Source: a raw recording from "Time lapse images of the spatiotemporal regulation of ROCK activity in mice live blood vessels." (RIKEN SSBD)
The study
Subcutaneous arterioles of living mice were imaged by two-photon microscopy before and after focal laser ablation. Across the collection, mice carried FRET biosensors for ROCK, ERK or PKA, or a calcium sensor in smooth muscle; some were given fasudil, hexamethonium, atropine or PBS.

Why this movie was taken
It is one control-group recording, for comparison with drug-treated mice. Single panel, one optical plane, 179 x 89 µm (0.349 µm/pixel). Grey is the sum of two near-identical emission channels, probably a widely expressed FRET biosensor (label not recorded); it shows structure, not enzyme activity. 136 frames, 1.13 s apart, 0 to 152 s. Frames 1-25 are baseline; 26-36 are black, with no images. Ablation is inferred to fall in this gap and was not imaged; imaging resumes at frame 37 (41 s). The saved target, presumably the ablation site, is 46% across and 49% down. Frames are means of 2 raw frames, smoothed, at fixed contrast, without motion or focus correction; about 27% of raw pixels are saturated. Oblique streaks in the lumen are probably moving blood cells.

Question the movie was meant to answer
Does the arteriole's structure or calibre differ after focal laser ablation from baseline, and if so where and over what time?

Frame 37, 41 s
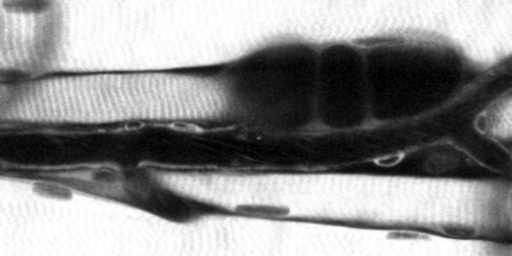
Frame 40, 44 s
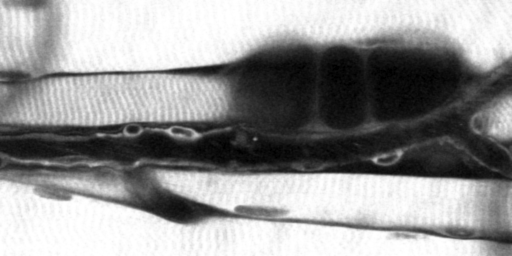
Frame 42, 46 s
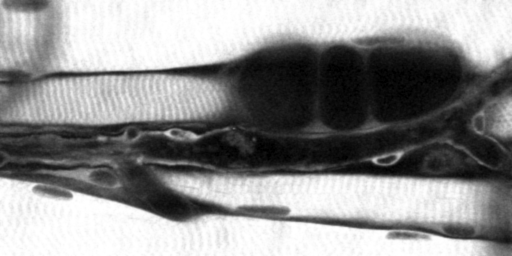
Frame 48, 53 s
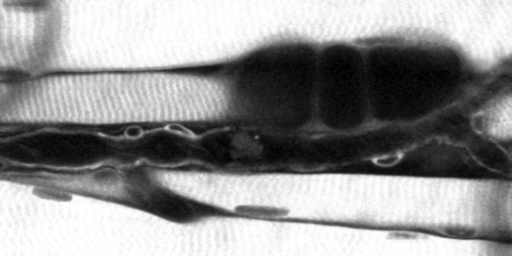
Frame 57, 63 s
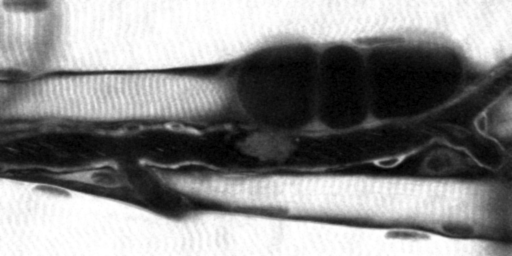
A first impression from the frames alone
The deepest constriction forms away from the injury and stops near the side-branch mouth. Frames: narrowing continues after imaging resumes at 41 s and peaks at 46-47 s beyond the branch, not at the wound. The grey-filled, nearly closed lumen gives way to an open dark lumen close to the branch mouth. Later frames with the nucleus beside the branch again in focus (about 109-113 s) show a dark lumen there, so focus alone does not explain the filling. Knowledge: gap junctions and nerves can spread constriction along arterioles. Inference: the signal may travel upstream and meet more responsive muscle, while cells beside the wound are damaged or relaxed by local dilators. The branch origin may mark a change in wall type.

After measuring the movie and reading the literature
Injured arteriole narrows least at its wound
After a laser injury to a small artery in one living mouse, the wall within about 10 µm of the wound narrowed least while the vessel 14-77 µm to one side squeezed hard for about ten seconds, tightest far from the wound only at the peak, and the cause is untested.

The tests that would settle this finding, volume imaging and smooth muscle calcium through the laser shot, cannot be run on these data, and one check came out partly against it. In ordinary-focus frames 44-45, the waist only 14-19 µm from the target is as tight as the distant stretch. The claim that the deepest constriction lies beyond 40 µm therefore holds only up to the peak, at 46-47 s, when a focus jump adds to it.

What survives, in one vessel, is narrower. Within about 10 µm of the wound the lumen keeps 0.62-0.71 of its baseline width through frames 41-43, while 51-77 µm away it falls to 0.03-0.33, at every threshold tried. Wall separation, measured independently, agrees, and kymographs show walls converging and parting smoothly over some ten seconds. Focus alone is excluded: the same jump at frame 57 leaves the lumen dark. 'Nearly closed' is not established, because blur, averaging of two raw frames and an off-axis plane all fill a narrow tube with grey.

Two further claims fail or stay open. The constriction does not stop short of the branch mouth; the mouth is as tight as any part and opens late (0.09-0.37 against 0.63-0.69 beyond, at frame 48), which ostium geometry could also give. No upstream-travelling signal is seen, and none could be: published conduction would cross this field in about 0.03 s. Onset is lost in the black frames. That the left is upstream is an inference.

Later the zones part: 51-77 µm recovers to 0.94-0.95 by 152 s, 14-30 µm stays at 0.58-0.67.

Among four other constricting movies, a pocket beside the wound stays open between closed flanks in one (other2, after a large plane shift), appears for a single frame in another, is ambiguous in a third, and is reversed in the fourth, whose lasting waist is at the wound. My earlier count of three of four was too generous. The fasudil vessel shows no constriction in the few seconds available. The branch boundary repeats in none.

I favour, at about 45%, constriction of intact muscle with a damaged wall at the wound that cannot shorten; that cause is untested. Strong constriction under hexamethonium argues against a need for ganglionic nerves, if the drug worked. Conducted constriction is known but strongest at its source in the nearest paper; remote constriction after laser injury is known in brain. The source paper was not found, so whether it reports this profile is unknown.

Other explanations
1) Focus/plane shift: sole cause about 10%; a contributor at frames 42-43 almost certainly. FOR, frame 43 excursion and the far-near gap being largest then. AGAINST, frame 57 has the same excursion with a dark lumen; frames 39-41 and 44 are narrow.
2) Conducted signal reaching more responsive muscle: about 20%. FOR, conduction is established. AGAINST, in PMC7431600 it is strongest at the source and decays; no lag is resolved. Not testable at 1.13 s: at about 2.5 mm/s (PMC6169741) 80 µm takes about 0.03 s.
3) Local dilators relax the wound zone: about 15%. AGAINST, the zone 14-30 µm away stays narrowed to 152 s.
4) Branch mouth is a distinct wall segment: about 10%. FOR, late opening. AGAINST, ostium geometry and off-axis plane give the same; 0 repeats.
5) Pressure or flow: cannot be excluded. The luminal aggregate is present from frame 38 and grows mostly after the peak, so it is unlikely to drive the onset.
6) A bulging endothelial or muscle cell, rather than ring constriction, makes the 14-19 µm waist: plausible, since a bright cell body lies there.

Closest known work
Nearest: PMC7431600 (opened): point electrical stimulation of mouse afferent arterioles, local plus conducted constriction. Same: constriction along the wall from a point stimulus. Differs: strongest at the stimulus and decaying with distance; no wound. Left as new: a wound zone that narrows less than its neighbours, in one vessel here.
PMC11406265 (opened): two-photon capillary injury, remote upstream constriction unrelated to distance, from 10 min to weeks. Same: laser injury, constriction away from it. Differs: brain, capillary, time scale.
PMC6169741 (opened): smooth muscle Ca2+ waves and constriction at about 2.5 mm/s. Differs: ex vivo, KCl, K+ channels blocked.
PMC9481242 (opened): two-photon optogenetic constriction stays within a few tens of µm. Differs: no injury.
PMC6971292 (opened): brain precapillary sphincters constrict more than neighbours. Differs: on the daughter branch, not the parent vessel.

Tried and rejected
Focus as sole cause: rejected (frame 57 against 43). Travelling front: no lag resolved. 'Deepest beyond 40 µm': narrowed after a check, because 14-19 µm is as tight in frames 44-45. 'Three of four movies have an open wound': withdrawn after; only one is sustained. A check's measure picked up dark tissue outside the vessel in other3 and possibly other5/6; checks use tight bands, but folded bright walls still limit them. Ridge widths jump between ridges in single frames near the aggregate. Right arm not measurable well.

PROCESSING. Each frame is a mean of 2 raw frames, smoothed: this can blur a narrow moving lumen grey and hide lags below about 1 s, but cannot create converging walls over 6 frames. One plane of an unregistered z position can mimic a narrower lumen off-axis. Saturation affects bright surroundings, not the dark lumen. Onset is lost in the 11 black frames, so an earlier, deeper constriction at the wound cannot be excluded. Tests not run, because they need other data: volume imaging, smooth muscle calcium, gap-junction block, imaging during the shot.

